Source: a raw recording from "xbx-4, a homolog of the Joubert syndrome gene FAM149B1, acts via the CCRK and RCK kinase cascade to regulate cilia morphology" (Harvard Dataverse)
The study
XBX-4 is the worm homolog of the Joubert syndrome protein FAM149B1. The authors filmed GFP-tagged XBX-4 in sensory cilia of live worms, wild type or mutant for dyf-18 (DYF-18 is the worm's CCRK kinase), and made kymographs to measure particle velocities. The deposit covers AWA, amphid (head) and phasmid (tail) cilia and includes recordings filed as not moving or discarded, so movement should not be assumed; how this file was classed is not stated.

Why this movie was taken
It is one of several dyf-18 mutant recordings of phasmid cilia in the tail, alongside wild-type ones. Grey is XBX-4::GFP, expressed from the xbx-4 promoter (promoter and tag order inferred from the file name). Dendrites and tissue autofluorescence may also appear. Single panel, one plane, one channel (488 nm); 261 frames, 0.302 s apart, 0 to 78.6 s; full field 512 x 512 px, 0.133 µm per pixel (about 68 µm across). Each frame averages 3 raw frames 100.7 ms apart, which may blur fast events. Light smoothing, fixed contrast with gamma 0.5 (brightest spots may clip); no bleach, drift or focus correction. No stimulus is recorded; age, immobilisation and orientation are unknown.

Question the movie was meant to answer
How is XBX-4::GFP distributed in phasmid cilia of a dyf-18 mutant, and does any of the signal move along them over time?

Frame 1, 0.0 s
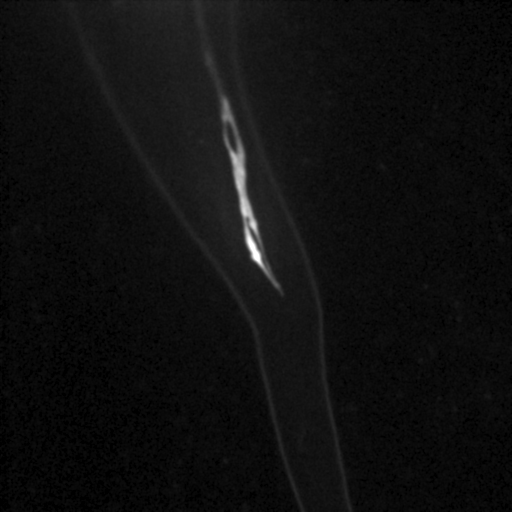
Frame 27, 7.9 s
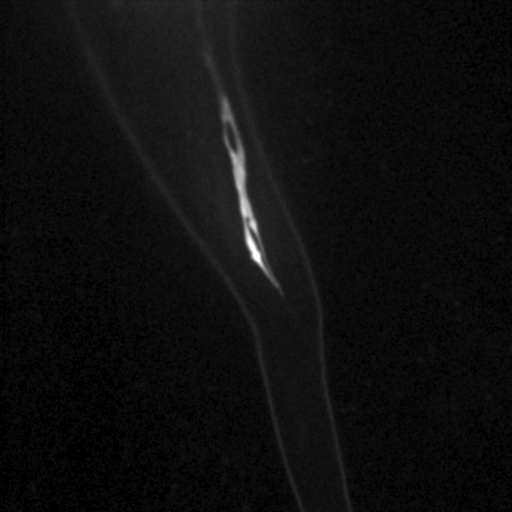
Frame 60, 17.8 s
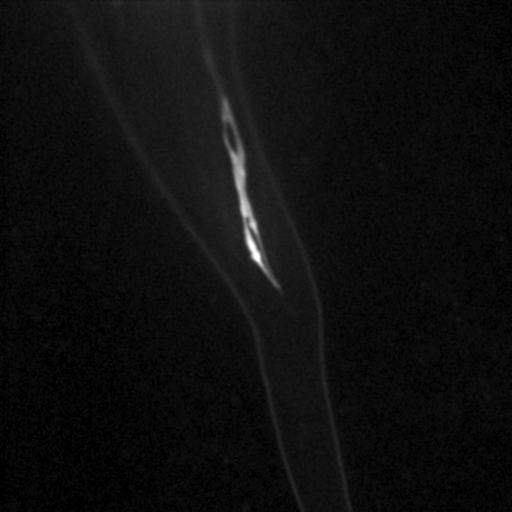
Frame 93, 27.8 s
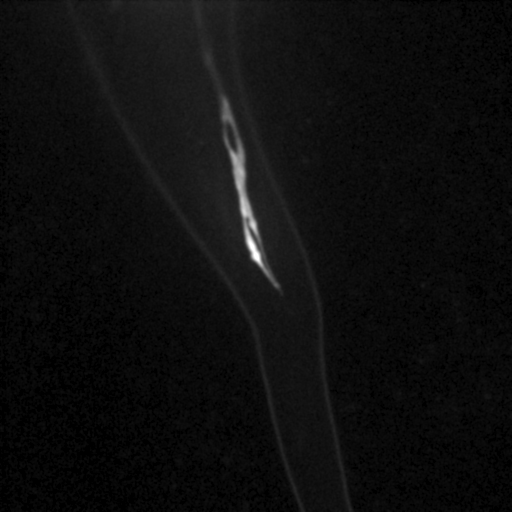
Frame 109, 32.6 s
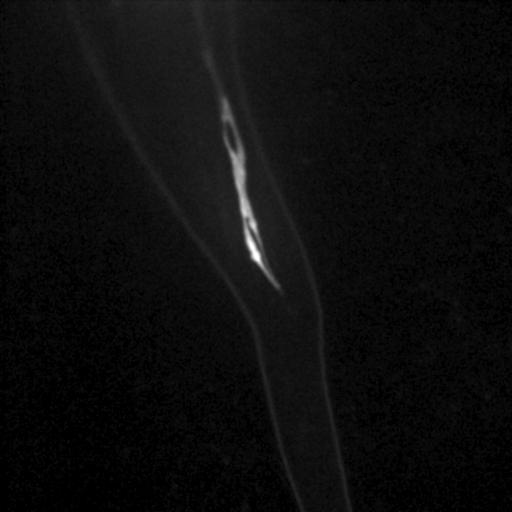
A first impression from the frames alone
Labelled bundle is about 27 µm long and brightest near its far end. Frames: XBX-4::GFP fills a bundle of roughly 27 µm and is densest in the distal part, short of the tip. Known: phasmid cilia are normally about 7-8 µm, and loss of DYF-18 lengthens cilia. The summary reports only 8-9 µm of label, brightest toward the base, in two wild-type recordings. Inference: the gradient appears reversed, and the extent is large even for an elongated cilium. Overlong cilia, XBX-4 spilling into distal dendrite, or both could explain it. A distal pool could mean failed retrieval, or that CCRK activity normally restricts XBX-4 to the proximal cilium.

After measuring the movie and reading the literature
Long label likely dendrite; cilium base unproven
The glowing bundle in this mutant worm's tail really is about 25 µm long, but its supposedly reversed pattern is also seen in normal worms, and the extra length is probably nerve-cell dendrite rather than cilium, although no marker shows where the cilium begins.

The test that would settle this, a marker for the ciliary base, does not exist in these movies, and a substitute based on transport failed in the mutant. The conclusion is therefore limited.

Phasmid neurons end in a short cilium pointing toward the tail tip, carried by a long dendrite. The first reader saw about 27 µm of XBX-4::GFP in a dyf-18 (CCRK) worm, brightest toward the tail end, and suspected overlong cilia with a reversed gradient. The measurement is sound: 24-26 µm above 10% of maximum, brightest 5-6 µm short of the obvious tip. It is stable through the movie, with sub-pixel drift; three-frame averaging cannot make it.

The reversal is not supported. A bulge with a dim thin end toward the tail tip occurs in 8 of 8 bundles, including 4 of 4 wild-type ones. At 4 µm tipward of the bulge, signal is 7-23% in mutants and 8-24% in wild type. In two of two wild-type bundles tested, XBX-4 moves tipward in the thin part, starting near the bulge, which fits a base there. No comparable fast movement was detected in dyf-18, so extending that position to the mutant is inference.

The head-side label does differ. In the main movie it stays at 45-58% of the bulge 8-12 µm away; in 3 of 4 wild-type bundles it drops to 7-11% at 4 µm, or from 25% to 3% between 4 and 6 µm, while still narrow and apparently in focus. That counts against view or focus as the whole explanation, although wild-type dendrites farther up are visibly blurred and wt_207 is cut by the field edge. Long label is seen in 2 of 3 mutant worms, since 178 and 177 match at 0.97. The exception, 173, drops to 7% by 8 µm with a thin, sharp, dim process.

I favour dendrite for the extra length, 65%: ordinary dendrite well in view (35%) or a genuine dendritic excess in the mutant (30%). A 22 µm cilium with its base at the proximal step is 25%; the step at 13-17 µm is real and unexplained. Cause and mechanism are untested.

The nearest paper opened, PMC9391949, reports longer amphid cilia in dyf-18 but no phasmid XBX-4. The source paper could not be read. Matched lateral z-stacks with a base marker would decide.

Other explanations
1. Overlong cilium of about 22 µm, base at the proximal step or bead, bright bulge a distal swelling: about 25%, raised after review. For: a signal step lies 13-15 µm proximal of the bulge in the main movie and a bead about 17 µm proximal in 178/177, versus 4-6 µm in wild type; CCRK/RCK loss elongates cilia. Against: the same bulge and tip geometry exists in wild type (8 of 8 bundles); about three times normal length would be extreme (general knowledge). Not excluded by transport: no fast tipward movement was detected in either the thin or the middle part of dyf-18 bundles.
2. Reversed ciliary gradient, i.e. failed retrieval or CCRK restricting XBX-4 to the base: about 5% on its own. Against: wild type has the same tipward profile. It would need rival 1 to be true.
3. Drift, bleaching, clipping or averaging creating the pattern: about 2%. Clipping flattens the bulge; drift is below half a pixel.
4. Unequal view or cropping exaggerating the genotype contrast: likely contributes. Wild-type movies show two bundles, the main movie one; wt_207 bundles run to the field edge within about 7-10 µm, and 178/177 also leave the field.

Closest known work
Nearest opened: PMC9391949 (Maurya and Sengupta 2022). Same mutant; dyf-18 loss elongates cilia, with ASH base and dendrite marked. It uses amphid neurons and a membrane marker, so XBX-4 distribution along phasmid dendrite is what would be left as new, if real.
PMC13126320 (opened): xbx-4 expressed in dye-filling amphid and phasmid neurons; no dyf-18 localisation. PMC11217292 (passages): ciliary OSM-3 must transit tens of µm of dendrite; DYF-5 loss gives overlong cilia. PMC12632803 (passages): rod cilia 3-6 µm; phasmid dendrites in septin mutants. PMC3555793 (opened): kinase loss lengthens cilia in culture. PMC8500422 (abstract only): bulged ciliary tips in ICK loss, mammalian. Not available: PMC8692433, PMC1855366.

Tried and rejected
Transport as a base marker (100 block shuffles per test): fast tipward movement in wt_206 right (0.196) and wt_207 right (0.310), both p below 0.01; not detected in the thin part of main (p 1.00 and 0.99), 178 (0.19), 177 (0.29) or 173 (0.71), nor in the middle of main, 178 or 177 (0.87-1.00). So it does not locate the mutant base, and a negative in dim or two-strand bundles is weak.
Measurements that went against me or are unexplained: slow correlation in main 4-9 µm in both directions (0.220 and 0.298, p below 0.01 in the first half; only proximalward in the second), with one fast proximalward p of 0.03; slow tipward signal in the middle of 177 (0.149, p below 0.01); slow signal in both directions in wt_207. With 40 comparisons uncorrected, no mutant velocity is claimed.
The earlier claim that the proximal width broadens in wild type holds for wt_206 right but not for all bundles. The a check background for dyf-18 173 is contaminated by gut-like glow, giving negative integrals; its a check profile (0.19 at 4 µm, 0.07 at 8 µm) is used. A thin proximal process in 173 is visible and fairly sharp for several µm yet dim, so focus does not explain it. The a check directional score saturated; a check failed and was rerun.

